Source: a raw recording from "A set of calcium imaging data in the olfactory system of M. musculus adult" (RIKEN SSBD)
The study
In vivo two-photon GCaMP imaging at several levels of the adult mouse olfactory system, comparing activity during nasal airflow and during odors at several dilutions.

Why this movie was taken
It is one trial of a concentration series (acetophenone and guaiacol at 1:900 and 1:2700, plus a blank) in a living, tracheotomized mouse. GCaMP3 (brighter when calcium rises) reports mitral/tufted cells, probably their dendrites in glomeruli (inferred). Odor: acetophenone 1:900 (inferred from the file label). Artificial sniffing, one cycle per 0.6 s (inferred). Stimulus times were not recorded; odor onset at about 55 s is inferred, and its end is not given. Both panels show the same 477 x 24 µm strip, 0.66 µm per pixel. Top: fluorescence, gray, lightly smoothed. Bottom: dF/F against the mean of 48-53 s, 4 µm blur, detector offset not subtracted: black no change, red +30%, yellow +80%, white +150% or more, blue -25%, cyan -50%. 211 frames, 0.104 s apart, each the mean of 3 scans, from 48.0 to 69.9 s of a 73 s recording. No motion or bleaching correction; only a narrow strip is seen.

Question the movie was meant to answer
Does calcium in the strip change during the odor trial, and if so where, when and in which direction?

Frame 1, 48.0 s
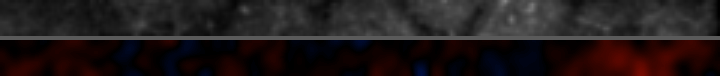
The strip crosses the olfactory bulb of a living mouse, probably its glomerular layer. There, axons of sensory neurons sharing one odorant receptor converge on a glomerulus and release glutamate onto mitral and tufted cell dendrites. Depolarization lets calcium enter those dendrites, directly and with spikes, and GCaMP3 brightens; periglomerular and short-axon cells restrain the response by inhibition. In other work, airflow alone, including artificial sniffing, excites sensory axons in about half of glomeruli, by different amounts (PMC13116878), so sniffing can drive some glomeruli rhythmically. The tracheotomy separates nasal airflow from breathing, and the experiment will ask how acetophenone, probably from about 55 s, changes this airflow-driven activity.

Before odor, the labelled neuropil forms diffuse patches tens of micrometres wide, divided by dim gaps that may be glomerular borders or vessels, with small bright spots that could be dendrites or cell bodies cut across. Most of the strip sits within a few percent of its baseline calcium. One region roughly 60 µm across, near one end and beyond the brightest patch, is raised slightly, by about 7% on average and 15% at most. Its glomerulus-like width suggests dendrites sharing input, perhaps in an active sniff phase or a spontaneous burst, though slight tissue movement could mimic this. A single frame cannot show whether it is rhythmic.

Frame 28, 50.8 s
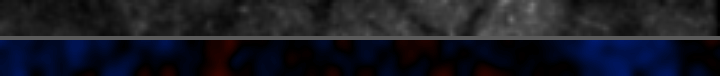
Before odor, the dendrites beyond the brightest patch swing rhythmically, probably because each artificial sniff gives their sensory axons a weak airflow pulse. Calcium there peaks near 48.0, 48.6, 49.3, 49.8 and 50.4 s, about 0.6 s apart, and drops below the reference in between. It is now about 7% below the mean, one of the deeper troughs. The swings are small, mostly within 5-8% either way, and a trough need not mean inhibition, because the reference averages peaks and troughs together.

The far end of the strip swings at the same pace, reaching its peaks about 0.05 s later, and the brightest patch follows more weakly. Partly shared timing fits a common airflow drive that glomeruli follow with different strength. Tissue movement in step with the sniff is a weaker explanation, since the fine structure shifts by less than about 0.2 µm per cycle, though a small focus change could still contribute. No sustained change has appeared, so this rhythm sets the background for judging the odor response.

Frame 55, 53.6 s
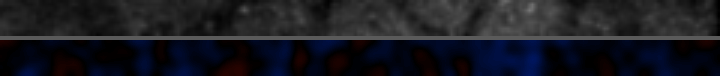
Before the expected odor, dendrites keep following the sniff rhythm without building a sustained response. Both ends of the strip peak nearly together, near 51.1, 51.6, 52.2 and 52.8 s, with the far end trailing by about 0.05 s, as expected if one airflow pulse reaches glomeruli of different sensitivity at almost the same phase. The peaks reach only about 4-7%, and the troughs near 51.3, 52.0 and 52.6 s fall to about -3 to -6%. One peak, beyond the brightest patch near 51.1 s, is nearly missing, so the strength of the drive or of local inhibition varies from sniff to sniff.

The brightest patch departs from this pattern. Its swings shrink and its mean sinks slowly to about 5% below reference by 53.1 s and again now, perhaps as its airflow drive weakens or local inhibition grows, although a slight focus drift could do the same. The tissue between the ends follows the sniffs only faintly, which argues against a change in brightness across the whole strip.

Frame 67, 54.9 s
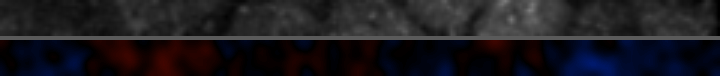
Still before the expected odor, the sniff rhythm continues and now spreads faintly across most of the strip, with peaks near 54.0 and 54.6-54.7 s and a return toward or below reference within 0.2-0.3 s each time. These are the latest of about twelve evenly spaced cycles, so they support a link to artificial sniffing rather than isolated events. Both times, a small zone beside the brightest patch stays flat or slightly low, so a uniform change in illumination is unlikely.

The last cycle is the strongest in the brightest patch: it rises first, by 54.5 s, reaches roughly 9% at 54.7 s, and is near reference now. Its lead suggests that these dendrites receive or amplify the airflow input slightly earlier than others. Such falls are small compared with the total fluorescence, so they do not demand that GCaMP3 decay unusually fast, and tissue displacement is not needed to explain them, though it may add a little. Beyond the brightest patch, calcium drops to about 4% below reference, its usual trough between sniffs. No sustained odor response has begun.

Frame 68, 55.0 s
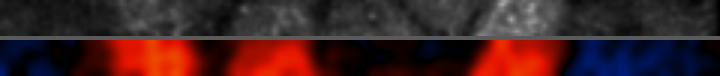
Three separate groups of mitral/tufted dendrites have now raised their calcium together, probably the start of the acetophenone response. Within about 0.1 s, the brightest patch and two zones toward the opposite end climb from near reference to roughly 25-35%, highest in the zone farthest from the brightest patch. Each is about 50-60 µm wide and ends near dim gaps, as expected if each is a glomerulus whose sensory axons share one receptor and release glutamate together onto its dendrites. One odorant commonly activates several receptor types, so several glomeruli can respond at once.

The neuropil between the second zone and the brightest patch stays flat, which argues against a brightness change or tissue shift across the whole strip. This rise is several times larger and more sharply bounded than the earlier airflow-driven swings. The region beyond the brightest patch is about 7% low, which matches a deep trough of its usual sniff cycle, so it shows no new inhibition. Whether the response lasts or follows the sniffs is not yet known.

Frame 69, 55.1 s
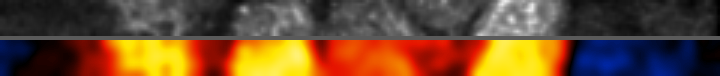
The odor response is growing steeply and recruiting more dendrites. In about 0.1 s, the three active groups more than double their rise to about 75-85%, and the second zone and the brightest patch have slightly passed the zone that led at 55.0 s. Such synchrony fits strong, shared glutamate release from sensory axons, probably with spikes adding calcium.

The neuropil between the second zone and the brightest patch, flat at 55.0 s, has now climbed to about 40% on the side of the second zone and about 25% next to the brightest patch, so its flatness was a delay rather than a lack of response. It may hold one or two glomeruli whose receptors bind acetophenone more weakly and reach threshold later. Out-of-focus light from active neighbours could add to the signal.

The region beyond the brightest patch is now about 9% low across a sharp border, which still argues against a strip-wide artifact. Its calcium should be starting to climb again with the next sniff, but instead it edges lower. Lateral inhibition could keep it quiet, though one missed upstroke is not yet proof.

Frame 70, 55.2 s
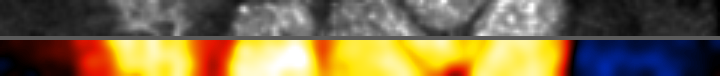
The odor response is now spreading its growth unevenly: the late dendrites between the second zone and the brightest patch catch up, jumping from about 25-40% to roughly 95% in 0.1 s. They resolve into two finely textured patches split by an oblique dim gap, probably two neighbouring glomeruli. Their rise matches that of the brightest patch and reveals fine structure of their own, so out-of-focus light cannot be the main source. The earlier suggestion that their receptors bind acetophenone more weakly is also less secure, because they differ more in latency than in size.

The early responders have begun to diverge. The second zone climbs to about 130%, while the first zone and the brightest patch gain less, reaching about 110%. A first sniff's worth of sensory input may be passing its steepest phase there, or periglomerular inhibition may be starting to restrain it.

The region beyond the brightest patch is about 10% low, the lowest so far, just when its next airflow peak was due. A peak does arrive at this time in the blank trial, so loss of this upstroke is the first sign that odor activity may suppress airflow-driven input there.

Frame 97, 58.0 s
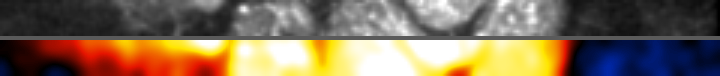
Each sniff now delivers a pulse of odor input, and on top of these pulses glomeruli differ in how they adapt. The brightest patch and the two late patches peak at 55.3 s, dip, and peak higher near 55.7-55.8 s at about 140-150%, so their growth comes in sniff-sized steps. The brightest patch then pulses every 0.6 s with large swings, from about 140% down to 100% at first and between about 105% and 75% by 57.8-58.0 s. The late patches pulse in step about 0.1 s later and keep peaking near 145-150%.

The first zone holds about 145% until 56.3 s, then falls to about 50%. The second zone exceeds the scale and starts to ease after 56.3 s, reaching about 135% now. Receptor adaptation, or inhibition of sensory terminals, could explain the differences; other work finds bulb output adapting while sensory input persists (PMC8474650). A small rounded patch between these two zones, probably a glomerulus edge, joins more slowly, passing 100% only at 55.8 s and levelling near 130%.

Beyond the brightest patch, calcium stays about 6-11% low for nearly 3 s and its 0.6 s swings shrink to a percent or two. Losing both level and rhythm makes odor-driven suppression more plausible, although a shift in airflow or focus could contribute.

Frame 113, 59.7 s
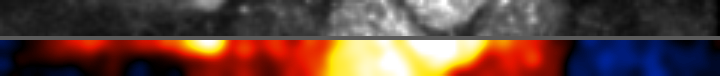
The odor response is shrinking to a few glomeruli while still pulsing with every sniff. The second zone, slower to decline than the first, drops from about 135% to 25% over 1.7 s, and the first zone falls from about 50% to 11%. The brightest patch steps down in sharp pulses, peaking at about 105% at 58.0 s, 85% at 58.6 s and 67% at 59.3 s, with troughs of 60%, 44% and now 30%. Each sniff thus still delivers odor but evokes less, which fits receptor adaptation or growing inhibition better than a single end of input; odor clearance after an unrecorded offset also remains possible. Dendritic structure stays in place as it dims, which favours falling calcium over drift.

The two late patches and the small rounded patch stay mostly above 110%, the late ones pulsing between about 120% and 147%, so the latest to respond are among the most persistent. Longer-lasting receptor activation is one explanation. Recurrent excitation is less favoured, because slice recordings found little of it among tufted cells within a glomerulus (PMC8664379).

Beyond the brightest patch, calcium stays mostly 5-11% low without recovering as its neighbour fades, so this dip does not simply track that neighbour's activity.

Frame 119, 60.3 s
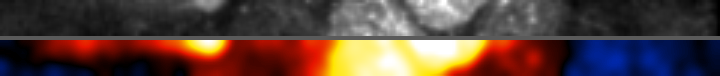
The persistent responders carry out another cycle of the sniff-paced pulsing that has run since onset, riding on the waning odor response. Dendrites of the brightest patch rise from about 30% to 44% at 59.9 s, then fall to about 18% by 60.3 s, so both peak and trough keep stepping down. The neighbouring late patch nearer the second zone rises from about 120% to 145% or more, but peaks slightly later, near 60.0 s, before easing back. Its lag of about 0.1 s recurs on every sniff and matches the order at odor onset, probably because its sensory input or dendritic recruitment is slower.

A rise and fall within 0.6 s fits one artificial sniff delivering a pulse of sensory glutamate. Dendritic spots stay in place and the two peaks differ in time, which makes tissue motion a weaker explanation, although a small focus change remains possible.

The second zone only dims further, to roughly 15%, while the small rounded patch persists. Beyond the brightest patch, calcium remains about 10% low and does not clearly deepen when its neighbour peaks, so pulse-by-pulse lateral inhibition is not evident.

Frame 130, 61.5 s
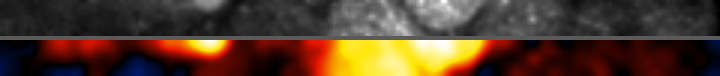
The dendrites beyond the brightest patch have come out of their roughly 6 s low, just as their neighbour's odor response runs out. Calcium there is still about 11% low at 60.9 s, nears reference at 61.0 s, reaches about 18% at 61.2 s, above any peak before odor, and is now about 6%. In the weaker acetophenone trial the same region is released at the same moment, so the end of odor input is a likely trigger. Waning lateral inhibition, returning sensory drive or rebound excitation could each explain it. In the blank trial this region also sags after about 57 s, but more slowly and while its 0.6 s swings continue, so a change in airflow may explain part of the low level, and odor better explains the lost rhythm.

The brightest patch peaks once more near 60.5 s at about 25%, then sinks to roughly 10% with barely a pulse near 61.1 s. The late patch nearer the second zone still pulses, near 60.6 and more weakly near 61.2 s, and ends near 90%. This repeated spacing supports sniff-locked input that is now weakening, perhaps as odor clears. The small rounded patch persists.

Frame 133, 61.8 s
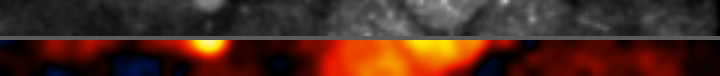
The late-responding dendrites are now losing their odor response quickly. In about 0.3 s, the patch nearer the second zone falls from about 90% to 45%, and its neighbour across the oblique gap falls from roughly 115% to 60%. Their fine structure dims in place, so calcium is probably falling as sensory glutamate release and firing stop. Halving in about 0.3 s is within reach of GCaMP3, whose signal decayed over roughly 0.2 s in beating heart cells (PMC4630588), unlike the slow waning at 59.7 s. No new pulse has appeared about 0.6 s after the weak one at 61.2 s, as expected if sniffs now carry too little odor. The small rounded patch declines less, from about 100% to 85%, so its dendrites probably still receive input or clear calcium more slowly.

Beyond the brightest patch, calcium dips to reference at 61.6 s and recovers to about 11% now, again about 0.6 s after its last peak. That spacing strengthens the case for returning airflow-driven activity, though the swing is small.

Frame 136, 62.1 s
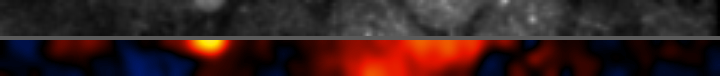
The late-responding dendrites keep losing calcium without another odor pulse. Over 0.3 s, the patch nearer the second zone falls from about 45% to 25%, and its neighbour across the oblique gap falls from about 60% to 35%. Both lose a similar fraction, nearly halving at the same pace as just before, so most of their input has probably stopped and the sensor is reporting leftover calcium. The small rounded patch dims less, to roughly 65%. Its dendrites probably still receive weak sensory input, though slower calcium clearance could also prolong the signal.

Beyond the brightest patch, the latest swing peaks near 12% at 61.9 s and is back near reference by 62.1 s. This rise and fall fits resumed airflow-driven input. Part of the first zone now sits about 5-10% low, perhaps from post-odor inhibition, though bleaching or drift could do the same.

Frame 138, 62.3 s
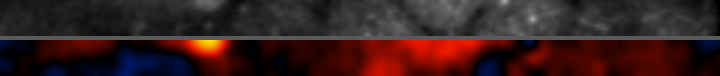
The late-responding dendrites keep losing leftover calcium, and no odor pulse interrupts the fall. Over 0.2 s, the patch nearer the second zone drops to roughly 15%, and its neighbour across the oblique gap to about 25%. Their fine structure stays in place, so falling calcium and GCaMP3 decay remain the best explanation, with little new glutamate arriving. The small rounded patch eases only to about 55%, so its slower decay continues. Weak residual input or slower calcium clearance could still explain it.

Beyond the brightest patch, calcium stays near reference at 62.2 s, then rises to about 8% across much of the region, while the brightest patch itself barely changes. This comes about 0.6 s after the previous rise and begins another airflow-like swing, now confined to dendrites that did not respond to odor. Part of the first zone stays about 5-10% low, which makes brief noise less likely without separating inhibition from drift or bleaching.

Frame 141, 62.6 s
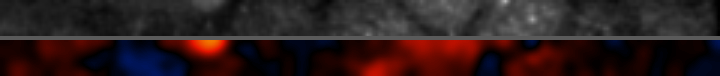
The dendrites beyond the brightest patch complete another weak calcium swing, so the small rise at 62.3 s was not an isolated fluctuation. Calcium there peaks at about 11% at 62.4 s and is back near reference by 62.6 s. Peaks near 61.2, 61.9 and now 62.4 s are about 0.6 s apart, which makes renewed sniff-locked drive from airflow considerably more likely. The far end beyond the first zone rises almost as much at 62.4 s, to about 8%, resuming the swing it showed before odor and pointing to a shared airflow drive.

The late-responding dendrites barely follow this cycle. The patch nearer the second zone falls to about 8% and its neighbour to about 17%, each losing a third to a half again, so leftover calcium is still clearing at close to its earlier fractional pace and little residual input needs to be invoked. The small rounded patch falls to about 40%, still the slowest to recover. Part of the first zone stays about 5-10% low through the swing, so its dip is more lasting than sniff-paced; inhibition, drift and bleaching all remain possible.

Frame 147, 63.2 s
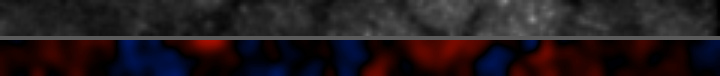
The dendrites beyond the brightest patch complete a fourth regular calcium cycle, dipping slightly below reference at 62.7 s, peaking near 10% at 63.0 s and returning close to reference by 63.2 s. Peaks near 61.2, 61.9, 62.4 and 63.0 s match the artificial sniff period, so airflow probably paces this signal. The far end beyond the first zone cycles with it, dipping at 62.7-62.8 s and peaking at 63.0-63.1 s, while tissue between them barely follows. This selectivity suits glomeruli with different airflow sensitivity. Fine processes beyond the brightest patch stand out more as calcium rises, but they move by less than about 0.2 µm per cycle, so brighter dendrites explain this better than sideways movement; a small focus shift cannot be excluded.

The small rounded patch finally loses most of its odor response, falling steadily from about 40% to 15%. Its residual input is probably ending, with leftover calcium clearing. The late patch nearer the second zone has reached its reference, while its neighbour across the oblique gap still holds about 10%. Part of the first zone stays slightly low.

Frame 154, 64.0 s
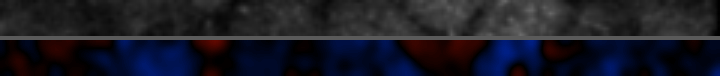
Two things are now happening: airflow-driven cycling continues in dendrites that stayed largely out of the odor response, while several odor responders settle slightly below their starting calcium. Beyond the brightest patch, a fifth peak of about 10% comes at 63.6 s, still about 0.6 s after the last. The far end beyond the first zone rises with it but holds until 63.7 s and returns to reference more slowly. That different decay suggests more than shared motion.

The former responders barely follow. The late patch across the oblique gap stays weakly raised, about 5%, while the one nearer the second zone is now about 4% low, the brightest patch about 6% low and the first zone about 7% low. The second zone is within 2-3% of its reference. Before odor the brightest patch did swing with the sniffs, so its silence now suggests that odor activity has left it less responsive to airflow. The undershoot differs between neighbouring responders, which favours post-odor inhibition or reduced excitability over uniform bleaching, though drift remains possible.

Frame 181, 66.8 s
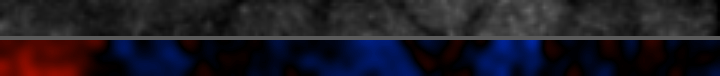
The odor responders stay quiet while dendrites at the two ends of the strip swing with every sniff. In the far end beyond the first zone, peaks come near 64.3, 64.9, 65.5, 66.0 and 66.7 s, each about 12-17%, with troughs of about 1-5% between them. Beyond the brightest patch, calcium peaks at nearly the same moments, at about 5-9%, and dips slightly below reference in between. This unbroken 0.6 s spacing firmly supports airflow drive. The far end again peaks about 0.05 s later and declines more slowly, as expected if the two sets of dendrites differ in input or calcium clearance, and its mean level is creeping upward.

The late patch across the oblique gap finishes clearing its calcium, ending close to reference, and the second zone also stays near reference. The late patch nearer the second zone and the brightest patch remain about 5-10% low, more than they fall in the blank trial, which favours lasting post-odor inhibition or reduced excitability. The first zone is also about 5% low, but it sags almost as much in the blank, so bleaching or slow drift may explain it.

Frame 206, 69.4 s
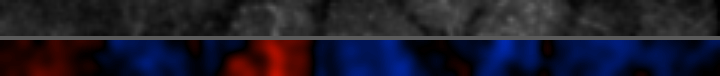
A single glomerulus-like group of dendrites, the second zone, becomes active again without recruiting the other odor responders. It stays near reference until 68.6 s apart from a faint rise near 68.2 s, then climbs to about 5% at 69.0 s and 11% now, reaching 20-25% along a fine curved process, probably a dendrite. In the weaker acetophenone trial the same zone also climbs alone, beginning earlier and reaching about 50%, while the blank shows no such climb, so this is probably a delayed after-effect of odor rather than a chance burst. Release from inhibition or slow recovery of tufted cell firing could produce it. Lingering odor is less likely, because the co-responders stay quiet. The signal rises between 69.0 and 69.4 s as both ends of the strip fall, so this is not simply their shared airflow swing. A local focus shift could sharpen the process, but the surrounding neuropil brightens too.

Both ends keep their 0.6 s rhythm, with far-end peaks of about 11-19% and smaller ones beyond the brightest patch, which is now about 7% low in a trough. The first zone, the late patch nearer the second zone and the brightest patch stay about 6-10% low.

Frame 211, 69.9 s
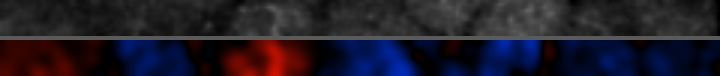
The second zone's dendrites hold raised calcium through a full airflow cycle, so their late activity is sustained rather than sniff-paced. The signal stays at about 20-25% along the curved process and about 12% around it, in an almost unchanged pattern. Continued tufted cell firing could maintain it; external tufted cells are known to burst spontaneously in slices (PMC8664379). A lasting focus shift remains possible, but less likely, because the weaker acetophenone trial shows the same zone holding a larger rise at this time.

Meanwhile both ends cycle together. The far end beyond the first zone climbs from about 5% to 17% at 69.6-69.7 s and is back near 6% by 69.9 s. Beyond the brightest patch, calcium rises from about 7% low to 4% above reference, then dips again. This peak comes roughly 0.6 s after the one at 69.0 s, supporting airflow drive.

The first zone, the late patch nearer the second zone and the brightest patch stay about 7-9% low, so their undershoot outlasts the cycle without resolving inhibition from drift.

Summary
Olfactory sensory axons that share a receptor release glutamate onto mitral/tufted dendrites in glomeruli, where local circuits shape the calcium that GCaMP3 reports. Before 55 s, this strip, probably glomerular, showed weak calcium swings of about 5% every 0.6 s, strongest at its two ends and probably driven by airflow. At 55.0-55.2 s, three glomerulus-like groups brightened together, and two patches between them followed about 0.1 s later. By 55.7 s all five reached about 140-150%. The response then pulsed with each sniff, most strongly in the brightest patch, while glomeruli adapted differently: the first zone fell to about 50% by 58.0 s, the second zone and brightest patch to about 25-30% by 59.7 s, and the late patches stayed strong until about 61.2 s. A small rounded patch joined slowly and persisted until about 63 s. Receptor adaptation, inhibition and odor clearance could all shape these decays. Dendrites beyond the brightest patch sat about 6-11% low during the response and almost lost their swings, then resumed them from 61.0 s. Several responders settled 5-10% low, but the second zone became active again at about 69 s.

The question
Yes: calcium clearly changes during the odor trial. Bounded zones rise by about 75-85% at 55.1 s and about 140-150% at 55.7 s, still strong in the late patches at 61.2 s and mostly gone at 62.6 s. The blank trial shows no rise above about 15% in these zones, the weaker acetophenone trial repeats the same zones in the same order, and guaiacol 1:900 drives a different set, so the rise is very probably a response to acetophenone. Image shifts within the sniff cycle are too small, below about 0.2 µm, to explain it. Decreases are smaller and less certain. The region beyond the brightest patch falls to about 10% low from 55.2 s and loses its rhythm in both acetophenone trials, while the blank sags more weakly and keeps its rhythm. The late undershoot at 69.9 s could include drift or bleaching, above all in the first zone, which sags in the blank too. Odor labels and times are inferred, each condition was compared in one trial, and the unrecorded offset leaves the decays partly unexplained.

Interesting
First, the two late patches start about 0.1 s after their neighbours, lag the brightest patch by about 0.1 s on each later sniff, and outlast most of them. Slower or longer-lasting receptor activation could explain this; strong recurrent tufted-cell excitation is less likely, given slice evidence (PMC8664379). I am confident of the order, which recurs at the lower concentration, but not of the cause. Sensory-terminal imaging would separate input from dendritic processing.

Second, dendrites beyond the brightest patch keep only about a quarter of their airflow swing during odor and rebound to about 18% at 61.2 s, perhaps because lateral inhibition suppresses airflow-driven activity. In other work, stronger excitation also comes with stronger suppression in subsets of mitral/tufted glomeruli (PMC11908152). I am confident of the cycling and moderately confident of odor-linked suppression, because the blank shows a weaker sag. Recorded airflow, changed sniff rates and blocked periglomerular inhibition would test it.

Third, the second zone reactivates alone at 69.0-69.9 s, to about 13%, while other responders stay low. The weaker acetophenone trial shows the same zone rising earlier and reaching about 60%, so I am moderately confident that it is a delayed after-effect of odor, perhaps release from inhibition that lasts longer after the stronger odor. Longer recordings at several dilutions, with a calcium-insensitive marker, would test that.

